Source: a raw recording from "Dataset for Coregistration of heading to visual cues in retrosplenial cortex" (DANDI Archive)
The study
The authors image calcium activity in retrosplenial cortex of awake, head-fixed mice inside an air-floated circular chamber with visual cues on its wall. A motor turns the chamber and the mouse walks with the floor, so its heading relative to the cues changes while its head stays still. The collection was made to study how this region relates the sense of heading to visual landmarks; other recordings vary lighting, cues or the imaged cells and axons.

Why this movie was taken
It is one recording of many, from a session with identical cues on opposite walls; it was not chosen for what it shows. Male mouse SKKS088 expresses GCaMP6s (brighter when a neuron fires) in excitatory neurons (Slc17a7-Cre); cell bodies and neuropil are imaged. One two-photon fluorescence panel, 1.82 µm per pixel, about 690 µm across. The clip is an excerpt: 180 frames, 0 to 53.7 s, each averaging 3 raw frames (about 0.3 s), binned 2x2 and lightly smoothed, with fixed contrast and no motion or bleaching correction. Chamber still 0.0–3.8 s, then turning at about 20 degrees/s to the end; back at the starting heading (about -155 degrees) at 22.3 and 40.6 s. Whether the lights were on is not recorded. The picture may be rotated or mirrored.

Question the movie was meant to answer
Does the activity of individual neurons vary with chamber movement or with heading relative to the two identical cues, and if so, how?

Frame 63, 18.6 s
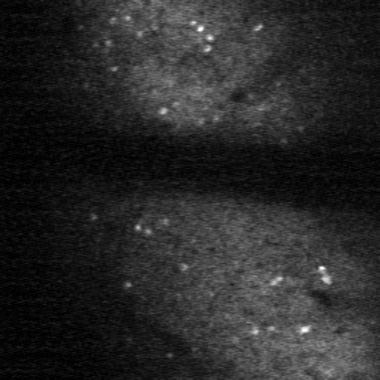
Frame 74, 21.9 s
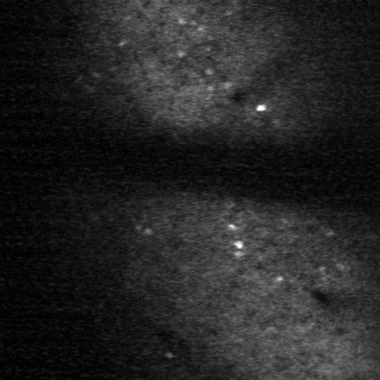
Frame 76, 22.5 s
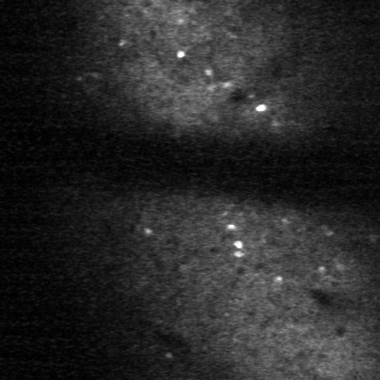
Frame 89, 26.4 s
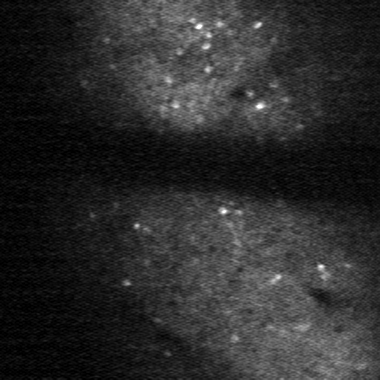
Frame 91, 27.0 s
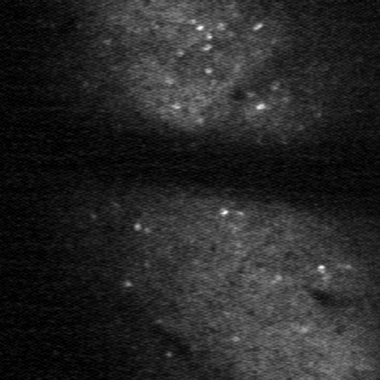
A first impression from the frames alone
The mid-hemisphere pair recurs about every half turn, so it may be a twice-per-turn unit rather than a failed once-per-turn one. The notes judged this pair against true heading and counted its firing near 50-80 degrees on turn 3 as evidence against tuning. That angle is almost exactly opposite the 230-260 degrees where it fired on turns 1 and 2. In the sheets the pair is bright near 16.5-16.8 s, moderate at 25.8 s, very bright at 35.1 s, bright at 42.9-44.4 s, and one member is on at 53.1-53.7 s. The spacings are roughly 8-10 s, against a half turn of about 9.15 s. Two identical cues would produce this if the cells follow the repeated view. Against it: no clear bout near 7 s, an extra bout of one member at 39.6-41.4 s, and a weak 25.8 s bout. Most bouts also occur in one tissue state, which may itself recur.

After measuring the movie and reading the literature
One of two touching neurons recurs about half-turn
As a mouse was turned past two identical landmarks, one neuron of a touching pair brightened in five of six half turns (three strongly, two weakly) and its neighbour kept no such rhythm, which fits landmark-following cells already described in this study but is no better than chance once the search over 122 cells is counted.

A retrosplenial neuron that follows a landmark should fire twice per turn when identical landmarks sit on opposite walls. The first reader proposed this for a touching pair. After registration the idea fits one of the two cells, and weakly.

The main test cannot be run: it needs many turns, and dark or single-cue recordings of the same cells. The substitute that can be run came out against certainty. Cell A, at lower left, fits the half-turn period (R2 0.35) better than the full turn (0.17), and random placement of its own bouts matches this in 0.5% of draws; but among 122 regions the chance that some cell does so is 0.44.

What is seen is this. A has six opportunities: three strong bouts, two weak, one missed at the end. Its rises after the first fall within 11 degrees when folded by half a turn; random phases do that with p = 0.001, or 0.017 if the rise at movement onset is kept. B, its neighbour, has almost no half-turn component (R2 0.05) and supplies most of the bouts at 39-42 and 53 s.

Tissue state matters. A's large bouts come when the tissue sits in its higher position and the missed one comes in the lower; static texture with active cells masked correlates with A at 0.41-0.48 over the clip. A full state regression removes 61% of A's variance and its high rank. With neuropil alone removed, A's best period becomes 23 s. On the other side, lean regressions on texture, shift and neuropil leave a half-turn fit of 0.29-0.39, and between 36 and 43.5 s A goes dark and lights again with the tissue still in the high state. Displacement can scale A's bouts without making that one.

The dual-cue clip shows a raw population recurrence near 9 s that 0 of 5 other movies shows. After state regression it is no larger than in two of those movies, and is absent in the lower tissue where the pair lies, so it is not support. Neuropil itself has a best period of 9.75 s, leaving arousal or posture as a serious rival.

I put a real twice-per-turn tendency in A at about 45%. That the cues cause it is inferred, since lighting and cue phase are unknown. It would not be new: the source paper reports landmark and alignment cells with two peaks under this cue arrangement, and rat work describes related symmetry-matched tuning. The useful corrections are that half a turn is the right yardstick for A and that the two cells must be scored separately.

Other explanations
1. Arousal, posture or locomotion bouts spaced 8-10 s (about 0.25). For: neuropil has its own best period of 9.75 s (R2 0.35) and peaks near A's bouts at about 16, 26 and 34 s; y-displacement autocorrelation has a local maximum at 8.1 s. Against: A's 43 s bout has no neuropil peak or displacement step.
2. An irregular or untuned cell that looks periodic because it was picked (about 0.2). For: chance 0.44 that some ROI of 122 fits as well; 3 of 122 do, and similar or larger counts occur at other periods (4 at 10 s, 5 at 18.3 s, 9 at 20 s). Against: the tight onset phase.
3. Focal shift switching A in and out of view (about 0.1 as sole cause). For: texture differs between states (0.82-0.85 across, 0.97-0.98 within) and tracks y-shift at 0.93-0.94. Against: A darkens and re-lights inside the high state.
4. Cross-talk from B: rejected; A and B dissociate at 13.5-15, 20-25 and 40-42 s.

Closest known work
PMC10082791 (opened, in passages), nearest: same experiment, reports two-peaked landmark and alignment cells with paired cues, over many trials and with light controls. Left as new: only that one member of a touching pair recurs near half a turn and the other does not, in one excerpt.
PMC9761682 (opened, in passages): rat retrosplenial cells with two- or fourfold tuning in symmetric multi-box spaces; free movement, electrophysiology; three quarters of four-way cells kept the pattern in the first dark trial.
PMC7318612 (opened, in passages): axial motion in awake mice creates apparent activity linked to behaviour; shown for synapses, so weaker for cell bodies.
PMC6055052, PMC7064342, PMC11399390 (search abstracts only): landmark and bidirectional-cell model; landmark coding in mouse retrosplenial cortex; symmetry codes in postrhinal and retrosplenial cortex.

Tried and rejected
- Pair as one unit: rejected, A and B differ.
- First registration attempt failed on a library argument and was redone.
- Population cross-validated phase at 9.15 s: raw 0.12, state-regressed 0.47, but it oscillates with test period because the two windows are about 22 s apart; not used as evidence.
- Population half-turn flip falls from 0.166 to 0.054 after state regression: upper tissue 0.128, lower tissue, where the pair lies, -0.009. Regressed, it does not exceed two of the other movies (other2 0.077, other3 0.087). So the population result is not counted for the explanation.
- 24 of the 40 most half-turn-periodic ROIs fall in two of eight phase bins, which suggests shared state more than tiling of headings.
- Earlier texture score near A included A's own pixels; repeated with active cells masked, and A's fall and rise within the high state held.
- Processing: three-frame averaging (0.3 s) and 0.7 px smoothing cannot create a 9 s rhythm; fixed contrast clips A's peaks; the two-dimensional, single-plane projection leaves depth shifts uncorrected and could change bout size; the 54 s excerpt, with one still period and about 2.7 turns, could by itself make a chance sequence look periodic. Bleaching and duplicated frames were not measured separately; the paper gives bleaching below 1% per minute.

